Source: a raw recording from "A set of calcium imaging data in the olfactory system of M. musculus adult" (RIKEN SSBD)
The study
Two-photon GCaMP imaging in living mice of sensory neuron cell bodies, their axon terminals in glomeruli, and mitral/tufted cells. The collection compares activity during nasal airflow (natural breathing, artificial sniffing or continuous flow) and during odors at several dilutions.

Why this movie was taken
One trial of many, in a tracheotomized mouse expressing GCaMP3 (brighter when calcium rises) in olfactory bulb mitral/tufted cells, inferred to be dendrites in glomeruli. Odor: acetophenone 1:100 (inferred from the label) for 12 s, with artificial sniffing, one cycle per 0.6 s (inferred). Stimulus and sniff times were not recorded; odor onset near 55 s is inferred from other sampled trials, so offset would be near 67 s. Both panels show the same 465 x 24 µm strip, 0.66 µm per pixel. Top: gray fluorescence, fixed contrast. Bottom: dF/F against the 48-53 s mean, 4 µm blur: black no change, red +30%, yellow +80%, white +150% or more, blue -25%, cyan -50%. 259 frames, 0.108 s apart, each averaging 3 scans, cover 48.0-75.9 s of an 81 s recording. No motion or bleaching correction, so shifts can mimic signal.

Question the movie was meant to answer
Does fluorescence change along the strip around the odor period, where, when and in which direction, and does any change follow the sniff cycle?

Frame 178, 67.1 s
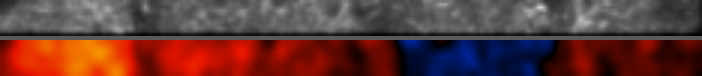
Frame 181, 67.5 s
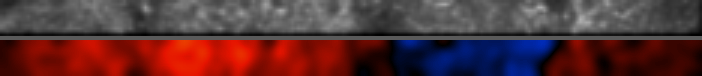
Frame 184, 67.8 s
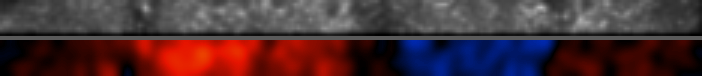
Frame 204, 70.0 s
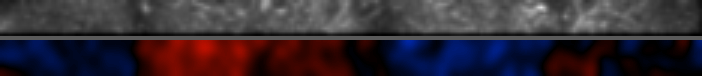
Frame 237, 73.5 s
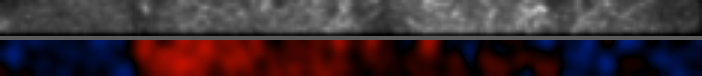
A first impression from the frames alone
Weakly driven middle tufts keep an odor after-activity for almost 9 s while the strongest responder goes below baseline. Seen: nearest middle tufts hold about 30% when outermost volleys stop, remain near 16-20% for several seconds and are still about 13% up at 75.9 s. The outermost tufts drop from about 45% to 6% between 67.1 and 67.8 s and then undershoot. The ranking of the two glomeruli therefore inverts after odor. Inference: this looks like an afterimage held by the weak responders. Indicator decay is an unlikely cause because neighbouring tufts clear quickly. Continued sensory firing, recurrent excitation, release from inhibition or an off-response are all possible. The notes report the same in sister trials.

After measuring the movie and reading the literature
Odor after-activity outlasts silence of strongest glomerulus
When the smell stops, the most strongly driven glomerulus goes quiet within about a second and dips below its resting level, but in four of four trials its neighbour stays above rest for the eight seconds still filmed, after a small extra brightening that is clear in three of the four.

No blank, sensory-terminal, airflow-stop or odor-clearance test was available, so what follows is a repeatable observation with an untested cause, in one strip.

In four of four trials, the end of acetophenone reverses the ranking of two neighbouring glomeruli. The outermost (A) follows every artificial sniff during odor, then falls with a time constant near 0.47 s and settles 6-12% below its earlier level. Its neighbour (B) stays at about +30-39% in the first seconds and +17-26% when the film ends, about eight seconds later. The right-hand areas E and F, which also followed the sniffs, return to near baseline.

Two parts of the first description change. B is not a weak responder: it opens near +150% and adapts. And it does not only hold its level: in three of four trials it rises at offset beyond anything in the odor period; trial 28 does not pass that test. The rise is confined to the middle of B and absent in the adjoining area C.

Imaging faults do not explain this. Shifts are at most 0.5 um, pre-odor drift is small in three trials, neighbours change in opposite directions, and A's clearance excludes slow indicator. Averaging three scans per frame cannot make a difference lasting seconds. The excerpt does hide B's return to baseline.

After odor B carries a small sniff-frequency component, absent before odor. It is about 0.02 on a mean near 0.3, the strongest frequency in two of four trials and within the top four of 54 in all, with a similar phase each time. This hints at continuing airflow-gated sensory drive, but most of the signal is slow. It could be recurrent or metabotropic excitation, or sustained sensory firing. Lingering odor is almost as likely: D, excited early and then silenced, recovers gradually as if leaving overstimulation, and A keeps a trace of ripple. Against much residue, A, E and F clear within one to two seconds. Phase cannot decide, since B's ripple lies close both to its own odor phase and to the airflow phase of D. I give a mixed sensory and bulbar after-response about 50% and lingering odor about 40%.

The source paper could not be read; the file name suggests that it may plot these traces. The nearest paper opened reports glomerulus-specific glutamate signals that return slowly after odor (PMC8059884); another reports occasional mitral off-responses to 15 s odors (PMC4219419). A 2013 paper titled for an odor afterimage could not be opened. This is a clean case of a known kind. Only the rise in the neighbour and its new sniff component might add something.

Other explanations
1. Lingering odor (nose or tubing), with B a sensitive, adapted or partly saturated glomerulus that recovers as concentration falls; about 40%. For: B's phase after odor is within 17-59 deg of its odor phase; D, excited in the first seconds and then flattened, regains sniff modulation over 3-8 s and ends at +4 to +14%; A keeps 0.005-0.008 of sniff modulation near its odor phase, above its noise limit of 0.004. Against: A, E and F clear within about 1-2 s, and A undershoots. Phase does not separate it from airflow: B after odor is within 5-20 deg of D's no-odor airflow phase and 5-50 deg of D's phase after odor. That is slightly closer to airflow, but small frequency errors could make the difference.
2. Release from lateral inhibition by A, alone; about 5%. For: timing and adjacency of the step. Against: release alone should restore the resting level, not exceed it by 30-40% for seconds.
3. Slow indicator decay or buffering; under 3%. A clears with tau about 0.47 s; B does not decay from offset in three trials but rises.
4. Motion, focus or bleaching; under 3%. Sideways shift at most 0.75 displayed px (0.5 um), vertical at most 0.45; neighbours change in opposite directions. Pre-odor slope in B is -0.003 to +0.009 per s; the largest, in trial 29, would add about 0.1-0.2 if it continued, but the other three trials have about zero or negative slope and show the same after-activity.
5. Spatial blur or scattered light from A or D; under 2%. B rises as A falls, and before odor D pulses at 0.05-0.07 while B shows 0.002-0.012.

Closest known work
Nearest paper opened: PMC8059884 (passages). Glutamate signals onto mitral/tufted dendrites include prolonged increases that return slowly after odor offset and vary between glomeruli for one odor. Same: glomerulus-specific slow return. Different: glutamate, not calcium; the passages read show no rise at offset and no inversion of ranking.
PMC4219419 (opened, passages): 15 s odors; mitral cells show slow responses and occasional off-responses, tufted cells adapt without off-responses. Cell bodies rather than neighbouring glomerular tufts.
PMC3578271 (opened, passages): odor-inhibited calcium in glomerular neuropil, thought postsynaptic; resembles D.
PMC8578712 (opened, passages): multisynaptic circuits may shape slow glutamatergic drive; cites metabotropic receptors for prolonged mitral responses.
PMC6397952 (opened, passages): mitral/tufted responses to concentration decrements.
PMC3610170 (opened, passages): sniff bursts can mimic offset responses; here the rhythm stays near 1.67 Hz.
Leads not opened: Patterson, Lagier & Carleton 2013, PMC3761593 (tried, not in the collection), whose title says odor representations "persist as an odor afterimage"; Matsumoto et al. 2009 on odor-induced persistent discharge of mitral cells (seen in reference lists). By title these already cover the main phenomenon.
Left as possibly new: only the rise at offset in the neighbour (3 of 4 trials) and its small sniff component, absent before odor.

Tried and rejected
Tested and rejected: motion, bleaching, saturation, colour scale, indicator decay, light spill. Subtracting a guessed detector offset of 8 raises B's values (for example 0.36 to 0.43 at px 175-200 in trial 26) and changes no conclusion. Rejected: "weak responder" (B peaks above +140%).
Did not work: separating residual odor from airflow drive by phase.
Against my reading: trial 28's step is inside the null; trial 29's sniff component is weak and its phase is furthest from B's odor phase (59 deg); C shows neither the step nor a clear sniff component although it shares the "middle" label; D's late recovery favours lingering odor.
Projection and excerpting: each frame averages three scans (0.108 s), which cannot create an eight-second difference and still samples the 0.6 s sniff about 5.6 times per cycle. Smoothing cannot make B rise as A falls. The excerpt matters: it starts 7 s before odor and stops 5 s before the recording ends, so return to baseline and any older drift are not seen, and dF/F depends on the 48-53 s reference.
Checks gave no useful passage; a check was refused because no searches remained.

